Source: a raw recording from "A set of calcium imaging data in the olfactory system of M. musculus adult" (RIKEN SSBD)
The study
In vivo two-photon GCaMP imaging at several levels of the adult mouse olfactory system (sensory neuron cell bodies, their axon terminals in glomeruli, mitral/tufted cells), comparing activity during nasal airflow and during odors at several dilutions.

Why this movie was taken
It is one trial of many in an odor series, not chosen for what it shows, and may be uneventful. A living, tracheotomized mouse; GCaMP3 in mitral/tufted cells of the olfactory bulb (dendrites in glomeruli, inferred). Odor: valeraldehyde 1:100 (inferred from the file label), lasting 12 s; onset about 55 s is inferred, so offset would be about 67 s. Artificial sniffing, one cycle per 0.6 s (inferred). Both panels show the same 290 x 24 µm strip, 0.66 µm per pixel. Top: gray fluorescence, lightly smoothed. Bottom: dF/F against the mean of 48-53 s, 4 µm blur: black no change, red +30%, yellow +80%, white +150% or more, blue -25%, cyan -50%. 252 frames, 0.111 s apart, each the mean of 3 scans, covering 48.0-75.8 s of an 81 s recording. No motion or bleaching correction; detector offset not subtracted, which affects dF/F size.

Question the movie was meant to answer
Does mitral/tufted cell calcium signal change around the odor exposure or with sniff cycles, and if so where, when and in which direction?

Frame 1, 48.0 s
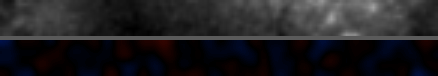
Mitral and tufted cells are the output neurons of the olfactory bulb. Each typically sends a primary dendrite into one glomerulus, where axons of sensory neurons expressing the same odorant receptor release glutamate onto it. Glutamate opens receptors on the tuft, the depolarization opens calcium channels, and calcium binding brightens GCaMP3. Periglomerular and granule cells oppose this drive with GABA, so an odor can excite some glomeruli while suppressing others or leaving them unchanged. Because sensory neurons also respond to airflow, artificial sniffing alone can pace the cells, as breathing does without odor in other work [PMC7378796]. Valeraldehyde, an aliphatic aldehyde, will test which tufts along this strip receive matching input.

At 48.0 s, about 7 s before the inferred odor onset, the cells are at rest under airflow. The brightest patch of neuropil, roughly 80 µm across, is probably one glomerulus, and the compact bright spots within it may be thick dendrites or small cell bodies. A dimmer patch toward the opposite end may be a second glomerulus, with weakly labelled tissue between. Their brightness reflects indicator amount as well as resting calcium. Fluorescence deviates only weakly from baseline, in small scattered patches of both signs that ignore the glomerular outlines. One frame cannot reveal sniff-locked calcium.

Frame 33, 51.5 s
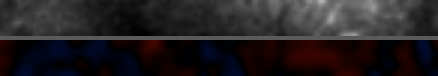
The mitral and tufted cells of the brighter glomerulus are already weakly paced by the sniff, before any odor. Calcium across its neuropil rises and falls by about 4% around baseline every 0.6 s, with crests near 48.5, 49.1, 49.7, 50.3, 50.9 and 51.5 s, and by about 6% in the presumed thick dendrite. The rise fills the glomerulus with one phase and fades in the tissue outside it, as expected if air moving over the epithelium makes receptor neurons release a little glutamate at each cycle; small movement would instead push neighbouring edges in opposite directions.

The dimmer presumed glomerulus follows the same rhythm more faintly, about 1.5% each way, and crests roughly 0.2 s later, a third of a cycle behind. Its output neurons may get their airflow input later, or inhibition may delay them. Mitral cells lock later in the sniff than tufted cells in other work [PMC7378796], so a different mix of the two could also explain it.

Neither glomerulus builds up a lasting change. These swings set the size of airflow drive that an odor response must exceed.

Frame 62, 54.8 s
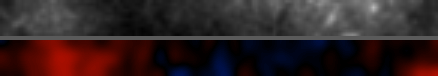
The mitral and tufted cells supplying the dimmer presumed glomerulus begin to activate: their signal stays within its small airflow rhythm through 54.6 s, then climbs to about +12% on average, and about +20% in its strongest parts, by 54.8 s. This is several times the resting swing and fills the glomerular neuropil, as expected if receptor neuron glutamate depolarizes many tufts together and calcium enters them. Valeraldehyde may be reaching matching receptors, with the true onset slightly ahead of the inferred 55 s; an unusually strong airflow-driven burst remains possible until we see whether it lasts.

The brighter glomerulus does not join in yet. Its tufts keep their weak sniff rhythm, about 4% each way, so the slight rise at 52.7 s and the dips at 53.6 and 54.2 s are opposite phases of that cycle rather than inhibition, and at 54.8 s it sits at baseline. Beyond this glomerulus, an edge patch also rises at 54.8 s, to about +8% overall and +15-20% at its core, perhaps as part of another responding glomerulus.

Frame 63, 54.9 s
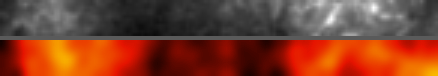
The mitral and tufted cells are now activated across both presumed glomeruli within a single 0.11 s step. Tufts of the brighter one jump from baseline to roughly +40-50%, with an elongated process, probably a thick dendrite, among the strongest. The dimmer glomerulus climbs from about +12% to +40%, reaching +60% in places, and the edge patch from about +8% to +45%, with its core near +60%, which makes a third responding glomerulus more likely.

Such an abrupt, shared rise, about ten times the brighter glomerulus's airflow swing, suggests synchronous glutamate release from receptor neurons as valeraldehyde arrives, close to the inferred onset. Tissue between the glomeruli rises only to about +12%, and bright structures stay in place, arguing against a general brightness change or large movement. The dimmer glomerulus and the edge patch both led the brighter one by one frame, perhaps because their receptor neurons reach threshold sooner; in other studies, glomeruli also differ in latency within a sniff [PMC8059884]. Whether the calcium persists will separate an odor response from a brief airflow-driven burst.

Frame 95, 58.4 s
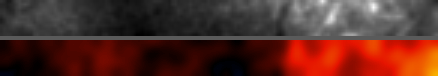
Every sniff of valeraldehyde now drives a pulse of calcium in all three patches: mitral and tufted cells peak near 55.0, 55.6, 56.2, 56.9, 57.4 and 58.0 s, so each airflow cycle probably carries odor to receptor neurons that release glutamate afresh. The brighter glomerulus peaks at about +83%, +93% and +85% over the first three sniffs, with its presumed thick dendrite passing +100%, then falls to about +60% by 58.0 s, while its between-sniff floor drops from about +50% to +30%. The response stops sharply at the glomerular border, as expected of receptor-specific input.

The edge patch keeps more of its drive, with peaks slipping only from about +87% to +76% and a floor of +45-55%. The dimmer glomerulus gives two strong pulses, about +50% and +45%, then steps down to steady pulses of +25-30% from a floor of +8-10%; its input weakens but does not end.

Falling peaks and floors during continued odor fit receptor neuron adaptation or GABA-mediated reduction of transmitter release. Tissue between the glomeruli also rises, to about +22% at 55.1 s, and decays within seconds, perhaps lateral dendrites or out-of-focus neuropil.

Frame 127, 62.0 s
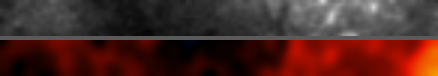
The mitral and tufted cells of the brighter glomerulus are losing drive although valeraldehyde should still be present, and they do so while pulsing at every sniff. Their peaks fall from about +55% at 58.6 s to +44% by 61.6 s and their between-sniff floor from about +29% to +18%, with the presumed thick dendrite fading along with the surrounding neuropil. The decline takes seconds and spans many sniffs, so it probably tracks weakening input: receptor neuron adaptation, or GABA from periglomerular cells reducing transmitter release. In other work mitral cell calcium falls to about half its peak within 15 s of continuous odor [PMC5719977], and habituation of glomerular responses after 30 s of odor is mostly peripheral [PMC4585128].

The edge patch weakens less, its peaks going from about +75% to +63% and its floor from about +46% to +36-42%. Its persistence argues against odor simply running out, and strengthens the case for a third glomerulus with its own receptor input. The dimmer glomerulus barely changes, pulsing between about +7% and +24-27% each sniff, so decline differs between glomeruli, which general bleaching would not produce.

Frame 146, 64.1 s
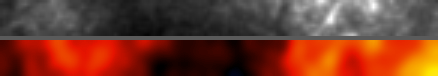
The mitral and tufted cells continue to be driven in pulses, one per sniff, on top of the slow decline. Within about 0.2 s the brighter glomerulus rises from about +18% to +41%, falls back by 62.5 s, and repeats this with crests at 62.8, 63.4 and 64.0 s. The dimmer glomerulus swings from about +7% to +25% and the edge patch from about +35% to +60%, while tissue between them changes by only a few percent. This timing fits a 0.6 s sniff: each airflow pulse probably carries valeraldehyde to receptor neurons, whose glutamate release drives calcium entry that is partly cleared before the next.

The dimmer glomerulus and the edge patch crest about 0.04 s after the brighter one. For the dimmer glomerulus this is far less than its 0.2 s lag before odor, so valeraldehyde has moved its peak earlier in the cycle. In other work strongly driven mitral cells fire earlier in the sniff, while tufted cells mainly fire more [PMC7378796], so mitral dendrites may contribute here.

The compact spot at the strip's edge brightens with the neuropil, and the pulses are several times the airflow-only swing, so movement and airflow alone account for little.

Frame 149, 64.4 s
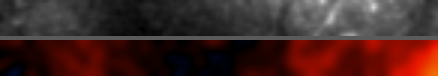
The mitral and tufted cells are in the falling phase of a pulse: after the 64.1 s peak, drive to their tufts drops and calcium clears faster than it enters. The decline runs through successive frames without a rebound, taking the dimmer glomerulus from about +26% to +7% and the brighter one from about +40% to +15%, with its presumed thick dendrite falling from about +52% to +18%. This suits the gap between one sniff's receptor neuron input and the next.

The edge patch loses a similar amount, from about +63% to +33%, but its core remains near +46%. Its tufts therefore seem to carry a larger sustained elevation beneath the pulse, from continued odor drive or calcium that is not fully cleared, while the dimmer glomerulus nearly empties each cycle.

A fall of this size is several times the airflow-only swing seen before odor, so it mostly reflects odor drive lapsing between sniffs. The compact spot fades with the neuropil, which leaves little need for tissue movement to explain it.

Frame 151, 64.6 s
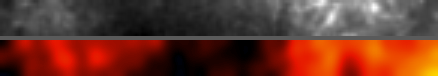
The mitral and tufted cells begin another pulse, as expected if the next sniff renews glutamate release from receptor neurons. Tufts in the brighter glomerulus jump from about +15% to +32% in one 0.11 s step, then gain a little more, to +37%, with the presumed thick dendrite among the strongest. The dimmer glomerulus rises more gradually, from about +7% to +12% and then +20%, while the core of the edge patch climbs from about +46% to +68%. Tissue between them stays near baseline.

Coming about 0.55 s after the last peak, this rise supports the roughly 0.6 s rhythm. The dimmer glomerulus now lags by part of a frame, whereas it led at onset, so that early lead was not a fixed latency advantage; its slower rise may reflect weaker or less synchronous input.

The compact spot barely brightens and dims slightly at the end, so a little tissue movement may be mixed in. The rise is nonetheless several times the weak swing that airflow alone gave before odor.

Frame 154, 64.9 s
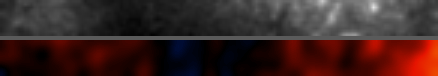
The mitral and tufted cells again lose their drive between sniffs, completing another full pulse, and calcium in their tufts clears before the next input arrives. The brighter glomerulus declines first, from about +38% to +20% by 64.8 s and +12% by 64.9 s, with its presumed thick dendrite falling too. The dimmer one holds near +20% at 64.7 s and +15% at 64.8 s, then drops to about +5%. It thus lags in both rise and fall, perhaps because its receptor neuron input arrives later or is less synchronous.

This low comes about 0.55 s after the last, supporting the sniff rhythm. The core of the edge patch falls from about +68% to +39% but keeps the highest floor, so its sustained elevation recurs.

Tissue between the glomeruli dips to baseline in the last step, and the compact spot brightens briefly before dimming. Slight movement could add to the fall, though it is much smaller than the glomerular change, and the dip is no firm sign of inhibition.

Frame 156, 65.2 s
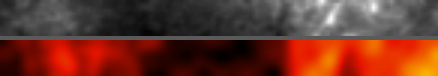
The mitral and tufted cells start another pulse about 0.6 s after the last, as expected if each airflow cycle renews receptor neuron glutamate release. Tufts in the brighter glomerulus move first, from about +12% to +21% at 65.1 s, then +36% at 65.2 s, with the presumed thick dendrite reaching about +50%. The dimmer glomerulus stays near +7% at 65.1 s and only then rises to about +20%. Its short lag has now recurred, which makes later-arriving input more plausible than noise.

The core of the edge patch climbs from about +39% to +62%. Some 10 s into the presumed odor, every sniff still evokes a pulse, but in the brighter glomerulus its peak is less than half that of the first sniffs and its rise from trough to peak is about 40% smaller. Its input has therefore adapted substantially without failing, whereas the dimmer glomerulus pulses almost as it has since its third sniff.

Tissue between the glomeruli changes by only a few percent, and the compact spot at the strip's edge dims at first and then brightens, so movement adds little.

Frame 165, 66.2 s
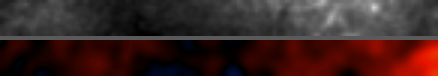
The mitral and tufted cells complete one pulse and run through another, so their drive still rises and falls at the sniff interval late in the presumed odor. Calcium in the brighter glomerulus drops from about +36% to +16% by 65.5 s, recovers to about +36% by 65.8 s, then falls to about +11% by 66.2 s, with its presumed thick dendrite following.

Tufts in the dimmer glomerulus hold or gain slightly at 65.3 s, have regained only about +14% at 65.7 s when the brighter one is already at +32%, and stay near +20% at 65.9 s as that one declines. Their lag has now recurred over several cycles, supporting later or slower input over noise.

The edge patch also trails the brighter glomerulus, reaching its low at 65.6 s, and again keeps the highest floor: about +33% overall there and +28% at 66.2 s, with the core somewhat higher. These lows and its peaks near +55% continue the slow decline seen since the first sniffs. The compact spot dims sharply at 66.2 s, so slight movement may deepen that one trough; tissue between the glomeruli stays slightly above baseline.

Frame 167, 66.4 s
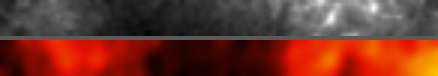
The mitral and tufted cells are driven into another pulse about 0.6 s after the last, just before the presumed odor offset. Calcium in the brighter glomerulus rises from about +11% to +25% in one frame, then to +35%, with its presumed thick dendrite reaching roughly +50%. The core of the edge patch recovers from about +33% to +67%, so receptor input still drives it strongly.

The dimmer glomerulus climbs from about +5% to +10%, then to +23%. It begins rising in the same frame as its neighbour this time, but gains most one frame later. That suits slower or less synchronous receptor neuron input better than a fixed delay.

Tissue between them ends only about 6% above baseline, so calcium entry in the tufts dominates. The dendrite changes from a forked outline to a sharper single process as it brightens, so a small focus shift may contribute. Because airflow alone moved the brighter glomerulus by only about 4% each way before odor, pulses should nearly vanish once valeraldehyde stops.

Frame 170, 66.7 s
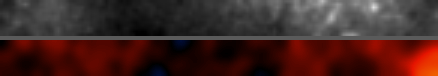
The mitral and tufted cells go through another gap between sniffs: receptor neuron drive lapses and calcium in their tufts falls faster than it is replenished. The brighter glomerulus slips slightly at 66.5 s, then drops to about +20% and +10%, and its presumed thick dendrite falls from roughly +55% to little above the surrounding neuropil. The dimmer glomerulus holds near +30-40% at 66.5 s before falling to about +10%. The two troughs nearly coincide, so its lag is barely evident in this fall.

The edge patch peaks last, at about +80% at 66.5 s, and keeps the highest floor, near +40%, so its sustained elevation lasts to the presumed end of odor. This low follows the last by about 0.55 s and resembles earlier troughs, so it need not mark odor offset. The compact spot dims at 66.6 s and recovers while the neuropil keeps falling, and intervening tissue dips slightly in patches, so movement probably still contributes.

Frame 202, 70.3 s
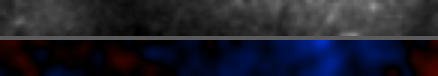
The mitral and tufted cells lose their odor drive within one sniff of the presumed offset: the pulse due near 67.0 s never comes, in any patch. Calcium in the brighter glomerulus decays with a time constant of about 0.3 s, reaching baseline by 67.1 s, and the edge patch falls from about +30% to under +10% by 67.3 s. This unopposed decay is about as fast as the fall after each sniff, so those falls need only input lapsing and calcium clearing. The high floor of the edge patch was odor drive rather than airflow.

The brighter glomerulus then settles about 5-8% below baseline, with its presumed thick dendrite near -11%, and its weak airflow rhythm, about 4% each way before odor, all but disappears. The dimmer glomerulus dips to about -6% and returns to baseline by 70 s, its own faint rhythm less affected.

Receptor neurons adapted by the odor may no longer answer airflow, lowering the glutamate that normally sustains resting calcium; GABAergic inhibition could do the same. In other work, suppressed mitral and tufted calcium is nearly always accompanied by reduced glutamate input [PMC8059884]. A small lasting displacement of the tissue may add to the deficit, but would not by itself silence the rhythm.

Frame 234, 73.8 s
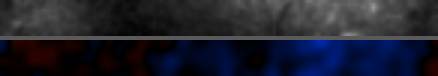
The mitral and tufted cells stay in their post-odor state: none of the odor-driven elevation returns, and the brighter glomerulus remains about 6% below its pre-odor level, with its presumed thick dendrite lowest at about -7 to -12%. Its sniff rhythm is only beginning to return, at about 1% each way against 4% before odor, so airflow still drives it weakly. The dimmer glomerulus sits at or slightly above baseline and keeps its faint rhythm, about 1.5% each way and again roughly 0.2 s behind its neighbour, so odor had shifted its timing only while it was present. The core of the edge patch flickers to about +13% at 72.0 s, then fades close to baseline by 73.8 s.

A deficit lasting several seconds in one glomerulus but not the other argues against uniform bleaching. The lost airflow response in the glomerulus that adapted strongly favours less input from adapted receptor neurons, though lingering GABAergic inhibition remains possible. The edge patch had strong odor drive yet shows no such deficit, so strong activation alone does not produce it.

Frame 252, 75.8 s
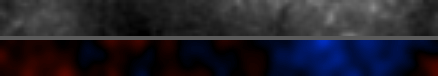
The mitral and tufted cells end the recording without the large pulses seen during odor, but airflow is regaining hold of the brighter glomerulus. These moments fall about half a sniff apart, and its tufts alternate between about 3% below baseline at 74.8 and 75.5 s and 6-8% below at 74.5, 75.1 and 75.8 s, a sniff-paced swing of about 2% each way. That exceeds its swing in the preceding seconds, yet remains well below the 4% before odor and the 12-20% under valeraldehyde, so the earlier pulses were mostly odor carried in by each sniff.

The dimmer glomerulus alternates about 2% each way and opposes its neighbour in these samples. This fits the later timing, by about a third of a cycle, that it also had before odor, so a residual airflow rhythm is more likely than tissue movement.

The brighter glomerulus's deficit has outlasted the presumed odor by over 8 s without clear recovery of its mean level, rather long for simple GABAergic inhibition. A returning rhythm suggests receptor neurons slowly recovering from adaptation; a lasting focus shift may still hold the mean down. The edge patch stays only slightly raised.

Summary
Mitral and tufted cells send dendritic tufts into glomeruli, where receptor neurons release glutamate onto them; the resulting calcium entry brightens GCaMP3. From 48.0 to about 54.6 s, airflow alone paced the brighter presumed glomerulus by about 4% each way every 0.6 s and the dimmer one by about 1.5%, a third of a cycle later. At 54.8 s the dimmer glomerulus and an edge patch, perhaps a third glomerulus, activated, and by 54.9 s the brighter one joined. Every sniff then evoked a pulse, 20 in all, the last at 66.4-66.5 s. Peaks in the brighter glomerulus fell from about +93% to +36% and its floor between sniffs from about +50% to +11%. The edge patch fell less, from about +87% to +55-60%, with a final floor near +30%; the dimmer glomerulus gave two pulses of +45-50%, then steady ones of +20-30%. Tissue between them rose to about +22% at first and soon settled near +5%. The next pulse never came, and calcium decayed with a time constant of about 0.3 s. The brighter glomerulus then stayed about 6% below baseline through 75.8 s, its airflow rhythm abolished and only partly returning, while the dimmer one dipped briefly and recovered.

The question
Answered yes for both. Calcium rose from 54.8 s, stayed elevated for about 12 s and collapsed by 67.3 s, in three patches with sharp borders; three repeat trials with the same odor show the same course, which supports odor-evoked excitation, although odor timing and identity are inferred. Calcium also followed the sniff before, during and after odor. Odor pulses in the brighter glomerulus were about four times the airflow-only rhythm, so odor dominates them. Breathing-related movement is small and cannot explain one phase throughout a glomerulus or pulses that stop with the odor. No sniff trigger was recorded, and uncorrected detector offset makes the percentages approximate. A decrease after odor is clear in the brighter glomerulus, but inhibition is unproven.

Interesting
First, odor retimed the dimmer glomerulus. Its crest lagged its neighbour by about 0.2 s under airflow before and after odor, but by only about 0.04 s during odor, and the repeats agree. In other work strongly driven mitral cells fire earlier in the sniff whereas tufted cells mainly fire more [PMC7378796]; a larger mitral contribution could explain it, as could faster receptor input. Confidence in the shift is high, in the cause low. Faster imaging on a recorded sniff trigger, with mitral and tufted cells labelled separately and receptor terminals recorded, would test it.

Second, decline differed between glomeruli: strong in the brighter one, moderate in the edge patch, and complete after two sniffs in the dimmer one. Receptor neuron adaptation is likely, since glomerular habituation after prolonged odor is mostly peripheral elsewhere [PMC4585128], but periglomerular GABA is possible. Imaging receptor terminals alongside, across dilutions, would separate them.

Third, after odor the brighter glomerulus lost its airflow rhythm and resting calcium together, and the rhythm regrew over 8 s, from about 0.5% to 2%. This recurs in the repeats and favours adapted receptor neurons that no longer answer airflow over focus shift or bleaching; lingering inhibition is not excluded. Confidence is moderate. Longer recordings, blank trials, glutamate imaging and local GABA receptor block would help.

